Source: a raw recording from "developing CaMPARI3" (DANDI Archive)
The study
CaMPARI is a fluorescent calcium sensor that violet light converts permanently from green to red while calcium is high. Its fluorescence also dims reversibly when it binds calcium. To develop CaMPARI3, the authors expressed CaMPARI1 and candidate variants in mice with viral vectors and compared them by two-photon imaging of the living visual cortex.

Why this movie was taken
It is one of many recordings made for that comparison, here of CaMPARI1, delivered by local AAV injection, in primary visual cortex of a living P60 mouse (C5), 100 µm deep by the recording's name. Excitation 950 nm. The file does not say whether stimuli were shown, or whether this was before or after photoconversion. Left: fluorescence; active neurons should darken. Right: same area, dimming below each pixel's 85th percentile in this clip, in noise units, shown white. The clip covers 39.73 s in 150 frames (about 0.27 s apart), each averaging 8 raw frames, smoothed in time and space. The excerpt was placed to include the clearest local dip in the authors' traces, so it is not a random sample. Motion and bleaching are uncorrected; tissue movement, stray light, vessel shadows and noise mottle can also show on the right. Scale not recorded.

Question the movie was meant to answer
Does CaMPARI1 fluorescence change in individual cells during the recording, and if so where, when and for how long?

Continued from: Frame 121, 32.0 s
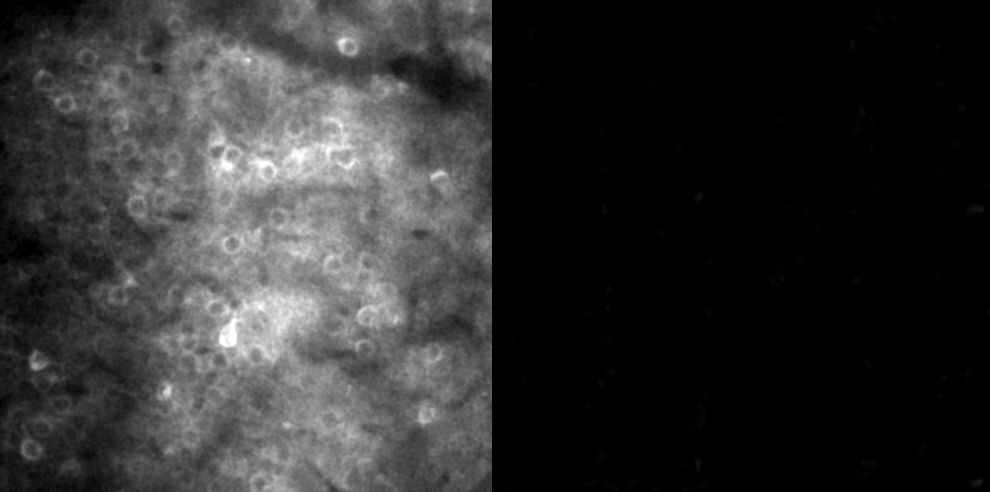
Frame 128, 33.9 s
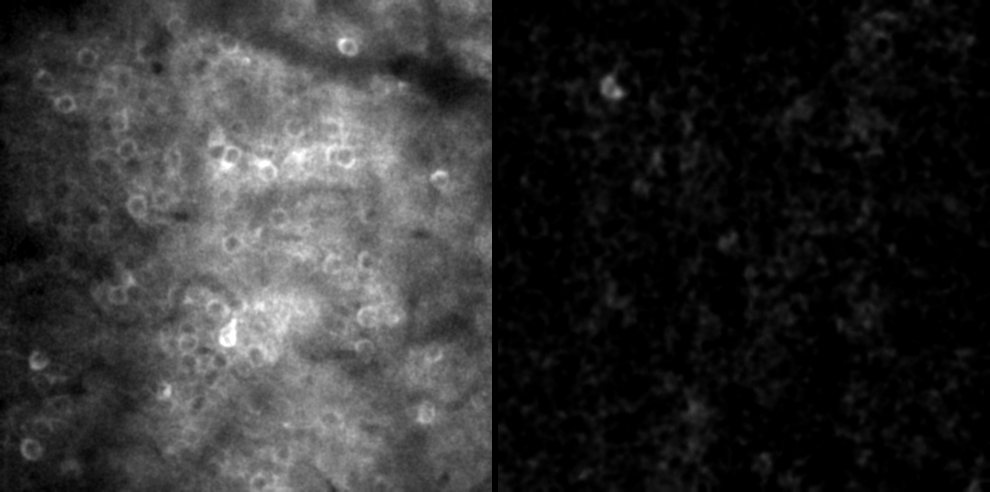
A new candidate neuron begins a rapid dimming in the upper left. It is 3% below nearby tissue at 33.1 s, 6% at 33.3 s and 9% by 33.9 s, a rise of about 0.8 s that is close to the limit set by smoothing. The spot covers a small bright body at the lower edge of a faint ring, and that body fades in place. If this is calcium, a spike burst is probably driving entry faster than clearance. A second, weaker dimming appears by 33.6 s on a mid-field ring-shaped neuron, reaching about 5%; the ring dims in place too.

The whole tissue darkens by several percent from 32.8 s, in the same proportion in dark and bright regions, which raises the mottle everywhere. Shared neuropil calcium or an optical change could cause that. The brightest soma shows its dark nucleus again only because it is less bright, and the left cap-like cell drops back from its unusually bright level without changing shape, so these do not show a focal shift. The upper-left neuron falls far more than its surroundings, so a calcium rise is its likeliest explanation; the mid-field one is less certain because it dims with the field.

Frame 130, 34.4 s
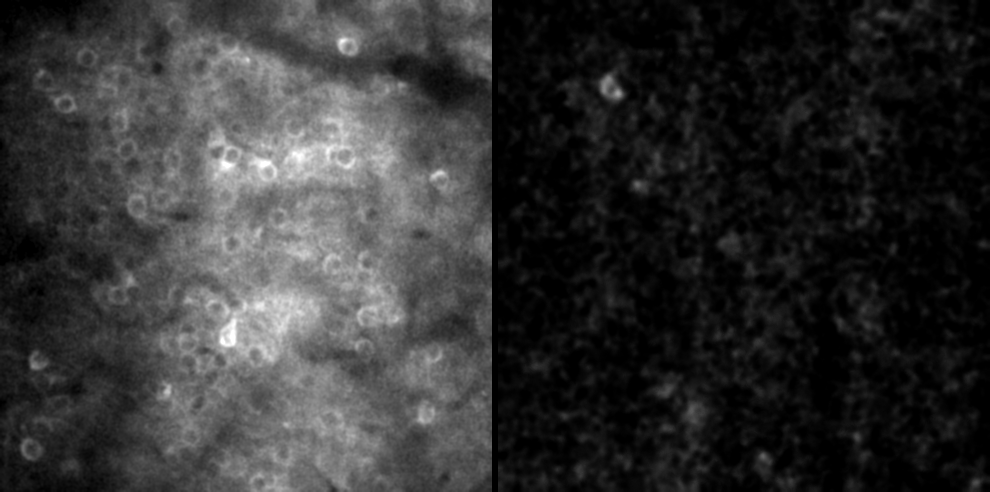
The upper-left candidate neuron stays about 9% below nearby tissue for the next 0.5 s, so its fast rise has given way to a plateau. By 34.4 s its dimming looks more like a ring around a dark centre, about the size of a soma. That pattern fits calcium-bound CaMPARI1 in cytoplasm around a sensor-free nucleus. With neighbouring structures in place, it makes a real calcium rise more credible, with spiking probably continuing or the sensor releasing calcium slowly.

Elsewhere the tissue as a whole darkens further and the mottle rises across the field. The site left of the upper cluster dims again, by about 5%, and so does the small soma below and to the left of the brightest one, by about 4%. Both have dimmed before when the whole field did. Neurons joining a shared bout of activity would behave this way, but so would sites unusually sensitive to a slight depth change, so they are weak evidence for firing. The brightest soma, by contrast, falls only as much as its surroundings this time. The mid-field ring is at its deepest, near 6%, between 34.1 and 34.4 s; its signal is brief and remains ambiguous.

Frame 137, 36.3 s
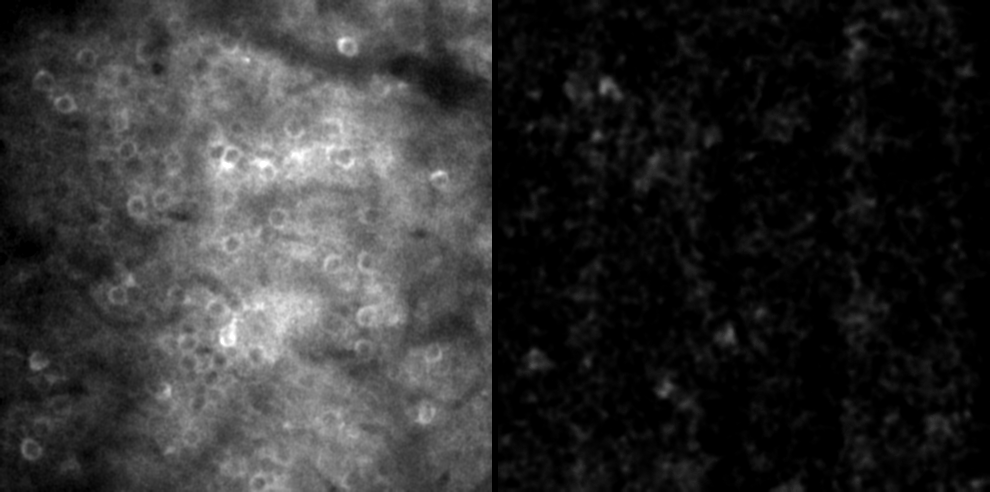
The upper-left candidate neuron has started a slow recovery in place. Its dimming is deepest near 35.2 s, about 10% below nearby tissue, and is still 8% at 36.3 s; it looks like a faint remnant mainly because the whole tissue has brightened since 34.9 s. A rise within about 0.8 s, a plateau of some 1.5 s and a slower fall would suit a spike burst with continued firing, then calcium clearance and release from CaMPARI1. Like the earlier lower-left neuron, it is among the better calcium candidates. The mid-field neuron is back near baseline after a dimming of 2 to 3 s.

The small soma below and to the left of the brightest one follows a different course, deepening to about 7% near 35.2 s and easing to 5% by 36.3 s. The brightest soma begins to dim at about 35.2 s, and the left cap-like neuron deepens to 7% by 36.3 s, even as the tissue around them brightens. Staggered timing and unchanged outlines argue against one whole-field shift or focal movement. Separate bouts of firing are the simpler reading, though the brightest soma's change, about 2%, is small.

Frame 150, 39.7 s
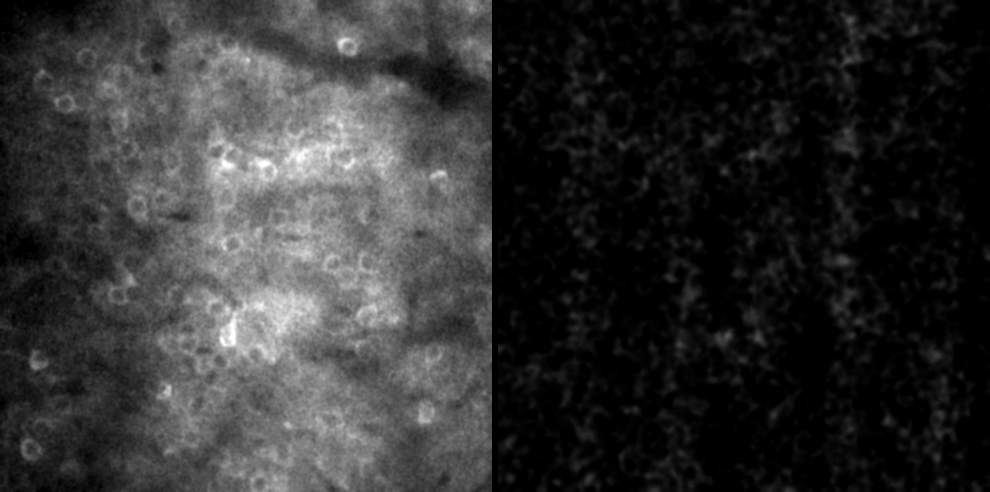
A ring-shaped neuron at the lower right edge dims quickly in place. Its signal emerges at about 36.5 s and reaches 10% below nearby tissue at 37.3 to 37.6 s; its ring fades without moving. It then eases, but only to 5 or 6% from 38.7 s to the end, so about half remains. That suits a short spike burst followed by slow release from CaMPARI1, perhaps with some continued firing.

The left cap-like neuron is deepest near 36.8 s, about 8%, and is almost recovered by 38.9 s. The brightest soma is about 4% dim at 36.8 to 37.6 s and then eases, its outline unchanged. A spot left of the upper cluster peaks near 37.3 s at 10%; it lies about one soma diameter from the off-ring site that dimmed repeatedly, so it is probably a different cell or process, and no clear soma shows there.

The upper-left neuron is still 6% dim at 37.3 to 37.9 s and reaches baseline by about 39.2 s, roughly 4 s after its deepest point, with a time constant near 2.8 s, close to the lower-left neuron's. Both remain strong calcium candidates: they dimmed in place, largely independently of the tissue around them, and recovered at a rate the sensor would allow. Without a spike record they stay unproven.

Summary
Upper-cortex neurons carry CaMPARI1 in their cytoplasm, leaving dark nuclei. Firing should let calcium in and dim the sensor, and calcium removal should restore it. Most somata stayed near baseline while a few dimmed in place at different times. Several were already dim at the start; the strongest, a triangular soma with a process, rose from 15% below nearby tissue to baseline by about 5 s. An upper-cluster neuron dimmed from about 4.8 s, was 10% dim at 7.5 to 8.8 s and had mostly recovered by 10.4 s. The lower-left ring-shaped neuron dimmed from 8.8 s, reached 28% at about 11 s and recovered by about 17 s; the cap-like neuron above it followed, reaching 17% at 12.3 s. After a quiet period, familiar sites dimmed by 4 to 9% around 23 s and eased over 2 to 5 s. The tissue was brightest and quietest from 28.5 to 32.8 s. An upper-left neuron then dimmed from 33.1 s, was deepest (10%) at 35.2 s and recovered by 39.2 s. A neuron at the lower right edge dimmed from 36.5 s and was still half dimmed at the end. Cells kept their outlines and positions throughout.

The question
Yes: CaMPARI1 fluorescence falls and recovers in individual cells. The best cases are the lower-left neuron (8.8 to about 17 s, deepest near 11 s) and the upper-left neuron (33.1 to 39.2 s). The upper-cluster neuron (4.8 to 10.4 s), the triangular neuron (0 to 5 s, onset missed) and the lower-right-edge neuron (from 36.5 s) are also good candidates. The tissue moved sideways by less than 2% of a soma's width, the lower-left ring lost more than half its contrast without changing diameter, and no cell brightened as strongly as these dimmed, so movement is an unlikely cause of the large signals. The cap-like neuron, the brightest soma, the small soma below it and the off-ring site are less certain: they tend to dim when the whole field falls by 2 to 5%, which could be shared activity, a slight depth change or a change in light. With no stimulus or spike record, calcium remains the likely cause rather than a proven one.

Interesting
1. Recovery looks limited by the sensor. The lower-left, upper-left and triangular neurons recover with time constants of 2.4 to 2.8 s, near the 3.4 s expected from the unbinding rate of purified CaMPARI1 (PMC6202339). The upper-cluster neuron loses most of its dimming between about 9 and 10.4 s, faster than that would suggest. Confidence is moderate. Simultaneous patch recording, or a calcium-insensitive second fluorophore, would show whether it differs in spiking or in something optical.

2. Two kinds of signal appear. The upper-cluster, upper-left and lower-right-edge neurons vary almost independently of the field, whereas the cap-like neuron, the small soma and an off-ring site left of the upper cluster dim mostly with it (for example near 11, 23 and 35 s). A faint soma-like patch at the off-ring site comes and goes with its signal. Shared input reaching some neurons and the neuropil is possible. Confidence is low. Recording locomotion, pupil size and a structural marker would test this.

3. The brightest soma seems to alternate between a ring and a filled shape, but this follows its brightness: it exceeds the displayed range when bright, and its outline and process never change. A new optical section is not needed to explain it. Confidence is high for the shape, low for why its brightness varies with the tissue.

